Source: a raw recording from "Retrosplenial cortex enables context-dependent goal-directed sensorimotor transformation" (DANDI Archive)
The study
Thirsty head-fixed mice learn to lick for water within 1 s of a 3 ms deflection of one whisker, but only during one of two background noises, which alternate every 20 trials; licking after a 10 ms tone is always rewarded. The authors ask how context changes the flow of cortical activity from sensation to movement.

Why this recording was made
It is one of many widefield sessions, not chosen for what it shows. The awake mouse's left dorsal cortex is imaged through the cleared skull; anterior is right, lateral up, midline along the bottom. The single grey panel shows change in jRGECO1a fluorescence (mouse line inferred); brighter means more neuronal population calcium, but blood volume and movement also alter brightness, with no haemodynamic or motion correction applied here. Single cells are not resolved. Grey runs from -3.4% to +9.4% dF/F, relative to each pixel's 25th percentile in the clip. Each of the 200 frames averages 15 raw frames (0.15 s), covering 0 to 29.85 s. Pixels are 27.8 µm; the picture is enlarged 2x. Pink noise plays (whisker not rewarded): whisker deflection at 2.9 s, no-stimulus trials at 17.2 and 26.3 s, no lick response logged in any. Other movements are not listed. The top right corner is outside the brain.

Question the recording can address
Does cortical fluorescence change around the whisker deflection, the no-stimulus trials or at other times, and if so where and when?

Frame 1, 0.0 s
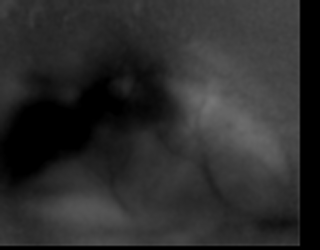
The recording follows pooled activity of thousands of neurons across the left dorsal cortex of an awake mouse. When neurons fire, calcium enters through voltage-gated channels and jRGECO1a brightens, mostly reporting superficial cell bodies and neuropil. From other work, a whisker deflection reaches the contralateral barrel cortex through brainstem and thalamus, then engages secondary somatosensory and whisker motor cortex within tens of milliseconds. In a rewarded context, activity can then spread to frontal and tongue-jaw motor areas that drive licking. Here pink noise signals that the whisker earns nothing, so the coming deflection tests how far sensory activity travels without a lick.

No stimulus has been delivered yet, but the cortex is already unevenly active. Posterior cortex, probably visual areas, and a belt running anterolaterally toward probable barrel cortex lie well below their own usual low level, saturating at the dark limit. Anterolateral sensorimotor and frontal cortex, and a strip beside the posterior midline, probably retrosplenial, are modestly raised. This probably reflects spontaneous, state- or movement-related activity. Because haemodynamics are uncorrected, increased blood absorbing light could deepen the posterior trough, so it cannot be read as neuronal silence alone. The thin dark lines are surface vessels.

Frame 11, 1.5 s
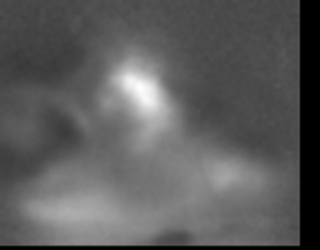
Probable barrel cortex activates well before the whisker is deflected at 2.9 s, so this is spontaneous or self-generated activity, not the evoked response. By 0.5 s a compact lateral focus rises from the formerly dim belt, alongside a weaker anteromedial focus, probably whisker motor cortex. The two areas are reciprocally connected in mice, and whisking or touch by the animal's own movement could recruit both, but whisker movements are not listed here.

The lateral focus dips at 0.6 s, then fires its strongest burst at 0.9 s, exceeding the display ceiling, with the anteromedial focus again beside it. It weakens at 1.1 s as activity extends along a sensorimotor band and into probable retrosplenial cortex. Medial areas dim at 1.2 s, barrel cortex falls almost to its baseline at 1.4 s, and by 1.5 s both it and medial cortex burst again. These are repeated bursts rather than one travelling wave. Posterior cortex has largely recovered from its trough, whose rapid changes in shape make slow blood-volume change alone an unlikely explanation. Uncorrected movement could still add to the abrupt, widespread brightening.

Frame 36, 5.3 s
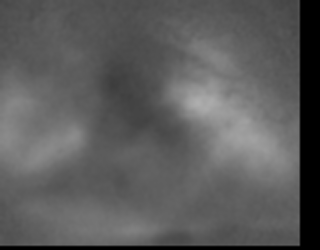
Activity moves forward across sensorimotor cortex just before the whisker is deflected. Barrel cortex bursts strongly at 2.4 s, then probable orofacial somatosensory and frontal motor cortex rise steeply at 2.7 s, so the deflection at 2.9 s lands on a surge already under way. The surge peaks near 8% dF/F at 3.0 s. Its early start fits a self-generated movement, though none is listed and no lick was logged.

Against this background, two small foci appear at 3.0 s and last to about 3.5 s, at the expected positions of whisker S1 and S2. Neither stood out just before the deflection, and another recording of this mouse shows foci at the same places just after its deflections. They are probably the evoked sensory response, small beside the ongoing activity, although one trial cannot exclude coincidence.

After a brief barrel focus at 3.9 s, barrel and frontal motor cortex form a dark belt by 4.1 s. A second anterolateral surge, as large as the first, interrupts at 4.5 s; the belt is deepest at 4.8 s. Reversals within 0.15 s are too fast for blood volume alone, so pauses in firing probably dominate. At 5.3 s the belt is recovering as the anterolateral band brightens again.

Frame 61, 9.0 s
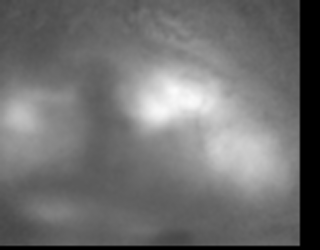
With no task stimulus in this interval, the cortex keeps generating its own activity, and the dominant site shifts among sensorimotor areas. Probable barrel cortex and posterior visual cortex form compact foci at 5.8 s while medial cortex dims. The anterolateral sensorimotor-to-frontal band returns at 6.5 s. As it drops sharply at 7.1 s, barrel cortex grows into a strong burst at 7.2 s; from 7.5 s it is linked to frontal cortex by an active chain, and it bursts again at 8.1 s.

At 8.4 s activity passes to probable orofacial somatosensory cortex and the adjoining band, while barrel cortex becomes low. The interval's strongest response then appears abruptly at 8.9 s, exceeding the display ceiling. It starts behind the orofacial focus, near the anterior edge of barrel cortex, and by 9.0 s has spread forward into probable orofacial or forelimb somatosensory cortex, with frontal motor cortex also active. This pairing suggests self-generated movement and its sensory feedback, perhaps of the face or a limb, though none is listed and no lick was logged. Bursts this large without a deflection show that brightness alone cannot identify a sensory response.

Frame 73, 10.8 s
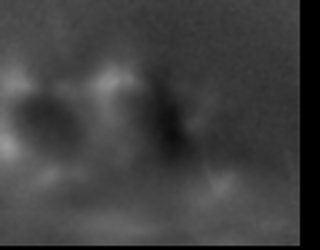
The cortex passes its activity between sensorimotor and visual areas, then drops into a widespread low, again with no task stimulus. The somatosensory burst shrinks by 9.3 s, too fast for a slow blood-volume change alone. The anterolateral band vanishes at 9.5 s and is back by 9.6 s, while visual cortex stays active until a brief lapse at 9.8 s. These drop-outs suggest repeated bouts rather than one sustained state.

Probable barrel cortex then grows from a small focus at 9.8-9.9 s to a strong burst at 10.1-10.2 s, this time including the expected position of the stimulated whisker. A compact focus ahead of it lies in probable forelimb or orofacial somatosensory cortex, while probable whisker motor cortex is only weakly active. This fits self-generated touch or movement involving whiskers and face, though neither is listed. The anterolateral band fades as barrel cortex peaks, then returns by 10.5 s with visual and probable retrosplenial cortex.

By 10.8 s most of the cortex has dimmed, deepest in a central sensorimotor belt, and the visual patch active 0.3 s earlier is now a trough. Firing may have stopped abruptly as a movement ended, exposing light absorption by blood drawn in after the earlier activity; brain motion could add to so wide a drop.

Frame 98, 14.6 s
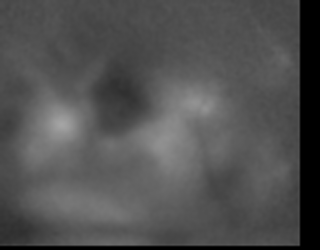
Probable barrel cortex now fires a series of bursts over more than two seconds, although no whisker deflection is delivered. It is dim at 11.4 s, when visual cortex and a small central sensorimotor focus, perhaps limb or face cortex, are active. Bursts follow at 11.7-12.0, 12.6-12.8, 13.2-13.4 and 14.0 s, separated by lapses; at 13.1 s barrel cortex is a clear trough. The burst at 12.6 s reaches the expected position of the stimulated whisker while others centre more anterolaterally, so different whisker or snout representations may dominate in turn. Probable whisker motor cortex is active alongside, clearly at 11.7-12.0 s and more weakly later. The series fits repeated self-generated whisking or touch, though neither is logged. Ring-like outlines at 13.8-14.0 s suggest brain motion too.

At 14.4 s activity switches to probable orofacial somatosensory and frontal motor cortex, which surge for a moment while barrel cortex is low. By 14.6 s they are fading, barrel cortex remains a trough, and visual and probable retrosplenial cortex are raised. Reduced firing could expose absorption by recruited blood, but the selective rises elsewhere argue against a uniform artefact.

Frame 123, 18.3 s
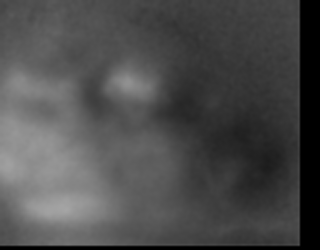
Barrel cortex bursts both before and after the no-stimulus trial begins at 17.2 s, so this activity cannot be a response to the task's whisker deflection. A strong barrel burst with probable whisker motor activity comes at 16.7-16.8 s. The cortex is then nearly even at 17.1 s; barrel cortex bursts again at 17.4 s, lapses at 17.6 s and exceeds the display ceiling at 17.7-17.9 s, with a weaker focus in probable whisker motor cortex. Spontaneous firing or self-generated whisking or touch could drive this familiar pairing, and its timing is probably coincidental. It is a useful control, because a large burst near a trial time does not require a deflection.

Beforehand, posterior visual cortex falls to a deep low at 15.2 s and recovers beside strong probable retrosplenial activity at 15.8 s. At 16.2 s visual cortex bursts strongly together with the anterolateral sensorimotor band, then dims by 16.5 s as a central sensorimotor focus, perhaps limb cortex, dominates. These reversals are too quick for slow blood-volume change alone.

Barrel cortex bursts once more at 18.2 s. By 18.3 s it has mostly subsided, visual and retrosplenial cortex are raised, and frontal cortex is low. With no lick logged, this may reflect the end of a movement, though absorption by recruited blood could deepen the frontal low.

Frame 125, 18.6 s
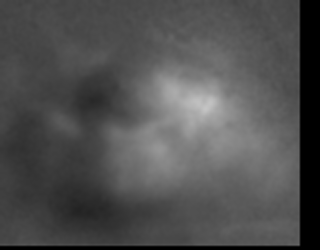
Activity shifts forward across the cortex within 0.3 s. Probable orofacial or forelimb somatosensory cortex and adjoining motor cortex, low at 18.3 s, brighten within a single 0.15 s step, together with a more medial focus, perhaps limb cortex. Visual cortex is still raised then and the retrosplenial strip only partly dimmed; by 18.6 s both are low. The medial focus is already fading while the anterolateral foci persist, and posterior barrel cortex is now a trough.

Joint recruitment of somatosensory and motor cortex fits the start of a limb or face movement with its sensory feedback, but none is listed and no lick was logged. It comes about 1.3 s after the no-stimulus trial began, so it is probably self-generated. The frontal rebound is too fast for clearing blood, weakening that explanation for the 18.3 s low. The posterior fall, spread over two steps, can follow simply from neurons falling quiet, since Thy1-jRGECO1a lines lose half their signal in 110-180 ms [PMC6181368]. Vessel texture sharpens laterally, which may mean brain motion or just vessels shading brighter tissue.

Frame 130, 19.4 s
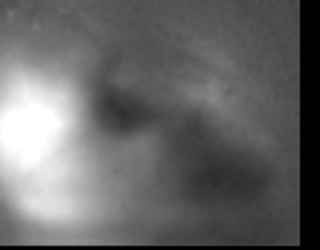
Posterior cortex, probably visual areas, fires two population bursts about 0.45 s apart, without any task stimulus. Visual cortex is low at 18.8 s, jumps with probable retrosplenial cortex at 18.9 s, then collapses by 19.1 s, when the retrosplenial strip reaches the dark limit. Both recover at 19.2 s, and by 19.4 s visual cortex saturates the display, its strongest activation noted so far.

The paired recruitment fits the dense connections between these areas. In other awake mice, brief spontaneous bouts near 5 Hz occur in visual cortex, and similar oscillations appear in retrosplenial cortex [PMC12894671], so this may be related, but two cycles at 0.15 s sampling cannot establish a rhythm. An eye movement or arousal change is also possible. The 18.9–19.1 s collapse is too fast for blood volume. In visual cortex it is near the fastest decay reported for jRGECO1a mice, half in about 110 ms [PMC6181368]; the retrosplenial drop is steeper still, so brain motion may contribute there.

Meanwhile, the anterolateral sensorimotor activity fades unevenly, medial frontal cortex falls and a barrel trough persists, so the second burst is regional rather than a uniform brightening.

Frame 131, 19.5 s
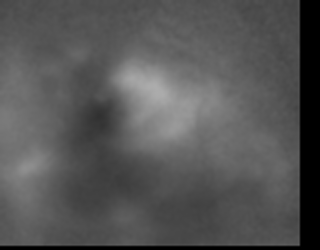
Visual cortex loses its burst within one 0.15 s step, and activity reappears, more weakly, in somatosensory cortex. Posterior cortex falls from display saturation to only modestly above its low level, leaving one faint focus near its medial edge, and probable retrosplenial cortex dims with it.

Meanwhile the anterior part of the barrel trough fills in. A lateral focus, probably anterior barrel or orofacial cortex, joins a more medial one, perhaps limb cortex, while medial frontal cortex partly recovers. The remaining trough lies farther back, next to visual cortex. This opposite change argues against uniform dimming. It could reflect the end of a visual burst and a new movement with its sensory feedback, though none is listed.

The collapse is fast but not beyond the indicator: Thy1-jRGECO1a lines lose half their signal in 110–180 ms [PMC6181368], so many neurons falling quiet together, to below their usual level, could nearly account for it if this mouse has similar expression. Blood volume changes more slowly. A calcium-insensitive control mouse showed far smaller steps over visual cortex, so motion is an unlikely main cause.

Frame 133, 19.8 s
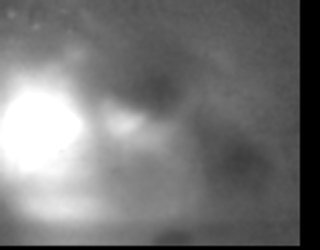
Visual cortex fires a third population burst, about 0.45 s after the one at 19.4 s, again without a task stimulus. Its faint medial-edge focus brightens as the surrounding area recovers at 19.6 s, and by 19.8 s a broad region exceeds the display ceiling, so its peak cannot be measured. Probable retrosplenial cortex rises with it, then a focus appears in the former trough just anterior, probably parietal or medial somatosensory cortex.

Three evenly spaced bursts strengthen the case for a visual rhythm, perhaps generated through thalamocortical loops. The spacing suggests about 2 Hz, but sampling every 0.15 s could make a faster rhythm near 4 Hz look this slow. That could also help explain the puzzling collapses between bursts.

The somatosensory activity of 19.5 s thins to a lateral band, then leaves a trough, while part of frontal cortex stays low. This opposing pattern argues against uniform brightening, though motion or blood volume could still contribute.

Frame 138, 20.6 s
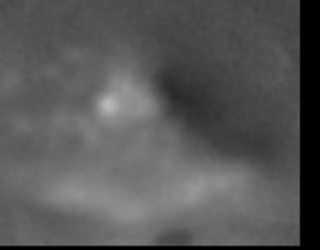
The visual rhythm appears to be running down. The large burst falls below display saturation by 20.0 s, then a smaller focus returns at the anterior edge of visual cortex at 20.3 s, about 0.45 s after the last burst, and has largely faded by 20.4 s. Fewer neurons firing together could produce this weaker, more local fourth beat, and its timing modestly supports the rhythm, though its true frequency remains uncertain.

A compact focus just anterior outlasts the visual bursts and stays in place from 20.0 to 20.6 s. It lies at the expected position of the stimulated whisker in barrel cortex, where the small focus appeared after the deflection, yet no deflection is delivered now. Locally sustained firing, or self-generated input from that whisker, could maintain it. Meanwhile, two troughs in somatosensory and frontal cortex join into a belt, deepest around 20.3 s. By 20.6 s activity returns along its posteromedial side, beside the focus and in medial frontal cortex, while its anterolateral side stays low. Reduced firing probably explains this pattern better than uniform motion, though blood absorption may deepen the belt. Probable retrosplenial cortex weakens but remains active, and no task stimulus accounts for these changes.

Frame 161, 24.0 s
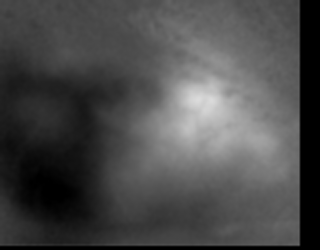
Cortical activity alternates between posterior, barrel and anterolateral motor areas, with no task stimulus, and ends in a strong motor-area surge. At 20.7 s probable barrel cortex and whisker motor cortex are active together as retrosplenial cortex becomes low. The sensorimotor-to-frontal belt is deeply low at 21.1 s. At 21.5-21.6 s an intense compact focus appears in probable orofacial or forelimb somatosensory cortex within a broader active band, and fades by 21.8 s while visual cortex is broadly active. Visual cortex then stays moderately active to 22.8 s, and barrel cortex fires a brief burst at 22.5 s.

Anterolateral somatosensory and frontal motor cortex first surge at 23.1-23.3 s, fall with most of the cortex at 23.4 s, then surge again from 23.6 s and strengthen to 24.0 s. Visual cortex recovers during this second surge, at 23.6 and 23.9 s, before dropping towards the dark limit at 24.0 s, so motor recruitment did not wait for visual activity to end. Self-generated limb or face movements with sensory feedback could drive the surges, though none is listed and no lick was logged. The final posterior drop takes one 0.15 s step, too fast for blood alone. Lateral vessel texture strengthens with the band, so motion may contribute, or vessels may simply shade brighter tissue.

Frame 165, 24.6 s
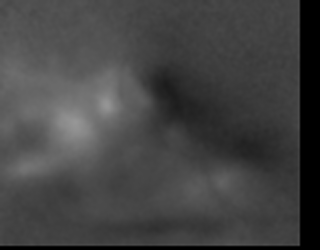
The motor-area surge, begun near 23.6 s, ends after roughly 0.8 s, while visual cortex fires one brief burst within it. By 24.1 s visual and probable retrosplenial cortex jump from deep lows to strong activity as anterolateral somatosensory and frontal motor cortex stays bright; by 24.3 s the posterior burst has collapsed. So rapid a rebound argues against blood as the main cause of the trough at 24.0 s.

The anterolateral band fades by 24.4 s and is a trough by 24.6 s. Lateral vessel texture fades with it; this fits a movement that ends, but the texture follows the band's brightness so closely that it need not mean motion. Probable barrel cortex, low throughout, recovers at 24.6 s as a compact focus at the expected position of the stimulated whisker, though no deflection is delivered. Smaller foci also border a dimmer patch of visual cortex, perhaps higher visual areas around primary visual cortex, while medial frontal cortex brightens weakly. No task stimulus accounts for this.

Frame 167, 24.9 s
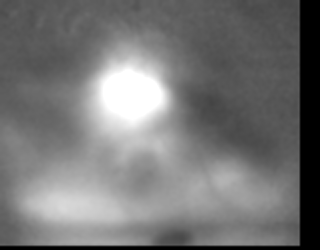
Probable barrel cortex fires one of its strongest bursts, just after a brief pause in posterior cortex and with no whisker deflection. At 24.8 s visual and probable retrosplenial cortex fall to the dark limit, while barrel cortex keeps a faint focus slightly anterolateral to the 24.6 s one. By 24.9 s that spot saturates the display, so its true peak is unknown. The retrosplenial strip rebounds strongly and probable whisker motor cortex brightens, but visual cortex recovers only modestly.

The familiar barrel-motor pairing again fits self-generated whisking or touch. Alternatively, a shared pause may have let many neurons restart together; in other work, quiet awake mice show such large, slow synchronous fluctuations in barrel cortex. The burst comes 1.4 s before the next no-stimulus trial, so no task event explains it.

A patch at the midline changes oppositely, brightening in the low and darkening in the burst, so motion or vessel effects probably contribute to the widespread swing, though less plausibly to the compact barrel peak.

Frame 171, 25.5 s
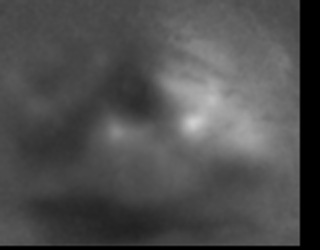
Activity passes from barrel cortex to limb, face and frontal motor areas, again without a task stimulus. Probable barrel cortex drops below display saturation by 25.1 s but is still strongly active, most in its lateral part, and declines over the next two steps until it is nearly gone at 25.4 s. A stepwise fade like this can follow from firing that winds down, given the quick decay reported for Thy1-jRGECO1a mice [PMC6181368]. Probable whisker motor cortex fades in parallel, again pairing the two areas.

A faint focus anteromedial to barrel cortex, perhaps limb cortex, appears at 25.4 s. By 25.5 s it is bright, joined by the anterolateral sensorimotor-to-frontal band, while barrel and retrosplenial cortex are troughs. This resembles the 24.0 s surge, fitting a self-generated movement with sensory feedback, though none is listed. It precedes the 26.3 s no-stimulus trial. Recruited blood may deepen the barrel trough. Lateral vessel texture returns with the band, which could be motion or only vessels shading brighter tissue.

Visual cortex dips deeply at 25.1 s and rebounds by 25.2 s, too fast for blood volume alone.

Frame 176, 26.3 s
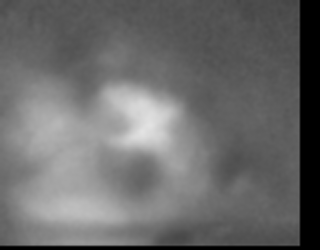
Probable barrel cortex restarts as another anterolateral motor-area surge ends, and it does so before the no-stimulus trial. The sensorimotor-to-frontal band peaks at 25.6 s and stays active at 25.8 s, while visual and probable retrosplenial cortex fall to the dark limit. By 25.9 s the band has collapsed, leaving a frontal trough. This surge lasts about 0.45 s, roughly half as long as the one that ended after 24.3 s, again fitting a brief self-generated movement, though none is listed. The lateral vessel texture ends with it, so motion may have contributed, or the texture may simply follow the band's brightness.

A small focus appears inside the former barrel trough at 25.9 s, strengthens at 26.1 s and becomes a broad burst by 26.3 s, joined by visual and retrosplenial cortex. Because it starts about 0.4 s before the trial, it probably reflects ongoing activity. Spreading local excitation could explain its growth, but probable whisker motor cortex recovers only weakly, so whisking is less clearly supported. A medial patch, perhaps trunk or limb cortex, lags behind. The posterior rebound is too fast for blood volume alone.

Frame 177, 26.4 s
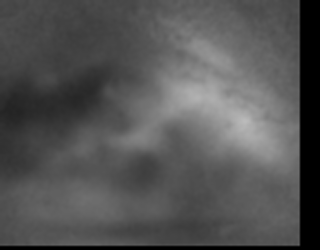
Activity swings back to the anterolateral sensorimotor-to-frontal band within one 0.15 s step, just as the no-stimulus trial begins. Probable orofacial or forelimb somatosensory cortex and frontal motor cortex brighten together, while the barrel burst shrinks to a weak strip along its posteromedial side. Visual cortex falls to a deep low and probable retrosplenial cortex dims.

This is the third such surge since 24.0 s, so the band's drop at 25.9 s may have been a pause in a series of movements. Limb or face movement with sensory feedback fits, but none is listed and no lick was logged. With no stimulus delivered, the timing is probably coincidental.

The barrel and visual losses are too fast for blood volume alone and near the fastest decay reported for jRGECO1a mice, half in about 110 ms [PMC6181368], so firing probably stopped abruptly in both areas. Vessel outlines reappear across the band; brain motion may exaggerate the swing, but the outlines rise and fall with the band's own brightness and need not mean motion. The medial patch that lagged the barrel burst stays low, so it was not simply delayed.

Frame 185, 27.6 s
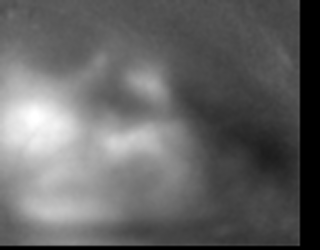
The anterolateral motor surge strengthens, then activity passes backward until visual cortex fires a large burst. At 26.7 s, while the band is bright, visual cortex falls far below its usual level to the dark limit, then returns to near baseline by 26.9 s. Probable orofacial or forelimb somatosensory and frontal motor cortex just reach display saturation at 26.9 s and are fading by 27.0 s. This surge lasts roughly 0.6 s, again fitting a self-generated movement with feedback, although none is listed and no lick was logged. Vessel texture persists throughout it, so motion may contribute, though the texture follows the band's brightness closely.

At 27.0 s most of the remaining cortex falls to or near the dark limit, too fast for blood volume alone, sparing a small focus at the anterior edge of visual cortex. Activity there broadens by 27.2 s, spreads back across visual cortex by 27.3 s, and saturates there by 27.6 s. Many neurons may be restarting together after a shared pause; arousal or eye movement could contribute.

Probable barrel cortex recovers from its trough as separate foci, while frontal cortex becomes low. The medial patch fills only after 27.4 s, again lagging its neighbours.

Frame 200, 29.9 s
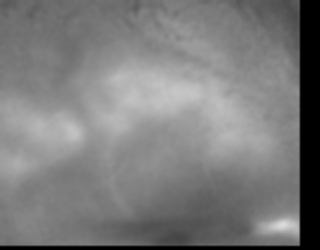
The cortex moves from large, synchronous posterior bursts to moderate activity shared among sensorimotor areas, with no task stimulus. Visual cortex loses its burst by 27.9 s, and the whole cortex is nearly even at 28.4 s. Probable barrel cortex restarts by 28.8 s, with the medial limb or trunk patch and a frontal focus, probably whisker motor cortex. By 29.1 s activity has split into several foci. At 29.9 s it forms an arc from barrel to frontal motor cortex, while the medial patch has faded and visual cortex is active again, near 5-6% dF/F.

No area falls to the dark limit after 28.4 s, and step-to-step changes shrink to half or less of their earlier size. This may mean a shift to a more aroused, less synchronised state, perhaps with whisking or body movement, though neither is listed.

A spot at the anterior midline brightens from 28.8 s and persists. Medial frontal firing is possible, but its place beside the dark midline strip, and a similar streak there in another recording of this mouse, make motion or a vessel change at least as likely.

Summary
The dorsal cortex links sensory and motor areas through thalamic input and reciprocal connections; jRGECO1a reports their pooled calcium. During pink noise, this awake mouse's cortex kept shifting activity among regions instead of settling into a resting level.

Probable barrel cortex burst repeatedly, often with probable whisker motor cortex, for example at 0.9, 1.5, 2.4, 7.2, 11.7–12.0, 16.7, 17.7 and 24.9 s, and was low between bursts. Most of these bursts centred anterolateral to the stimulated whisker's expected position. Orofacial or forelimb somatosensory and frontal motor cortex surged throughout, including 3.0, 4.5, 9.0, 14.4 and 16.2 s, and more often after 23 s. Visual and retrosplenial cortex fired at 18.9, 19.4 and 19.8 s, with a weaker visual focus at 20.3 s. A large visual burst followed at 27.6 s, then smaller fluctuations and moderate activity in an arc from barrel to frontal cortex by 29.9 s.

Self-generated movement and internal network dynamics probably both contribute, but movements are not listed. Blood volume and brain motion remain mixed into the signal, although a calcium-insensitive control mouse showed much smaller fast changes over the same cortical areas. Area names are inferred from position.

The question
The movie answers this partly. Cortical fluorescence clearly changes, mostly without any relation to task events. Around the deflection at 2.9 s, the largest change was an orofacial and frontal surge that began at 2.7 s, before the stimulus, and peaked at 3.0 s. Within it, small foci appeared at the expected positions of whisker S1 and S2 from 3.0 to about 3.5 s. Another recording of this mouse shows foci at the same places after its deflections, so they are probably the evoked response. The pair also appeared briefly without a deflection (10.1–10.2, 15.9, 20.1 s), so one trial cannot prove it.

Around the no-stimulus trials, barrel cortex burst at 16.7 s as well as 17.4 and 17.7 s, while at 26.3–26.4 s activity swung from barrel to anterolateral cortex. Equally large changes away from trials (0.9, 9.0, 19.8, 24.9 s) suggest coincidence. Without rewarded-context trials, context effects cannot be judged.

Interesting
1. Visual cortex burst about every 0.45 s from 18.9 to 20.3 s. This could be a rhythm of about 2 Hz, or one near 4.4 Hz aliased by 0.15 s sampling; other awake mice show bouts near 5 Hz in visual and retrosplenial cortex [PMC12894671]. Confidence is moderate in the repetition, low in the frequency. Spectra of the unaveraged frames, with pupil video and visual cortex electrodes, would test it.

2. Barrel and probable whisker motor cortex rose and fell together without deflections more than average cortex did (correlation about 0.6 after removing the shared signal), though not always (weakly at 10.2 and 26.3 s). This could reflect whisking, touch or shared spontaneous drive. Confidence is moderate in the pairing, low in its cause. Whisker video, then silencing one area or blocking whisker input, could separate these.

3. Anterolateral sensorimotor surges late in the movie (23.6–24.4, 25.5–25.8, 26.4–26.9 s) each coincided with a posterior collapse, but visual cortex burst during the first at 24.1 s and also collapsed without a surge at 24.8 s. Brief movements might switch cortical networks. Confidence is low: movements are unlisted, and the vessel texture that suggests motion follows the band's brightness too closely to decide. Some collapses are near or beyond the fastest decay reported for jRGECO1a mice, half in 110–180 ms [PMC6181368]. Body video with motion and haemodynamic correction would test this.

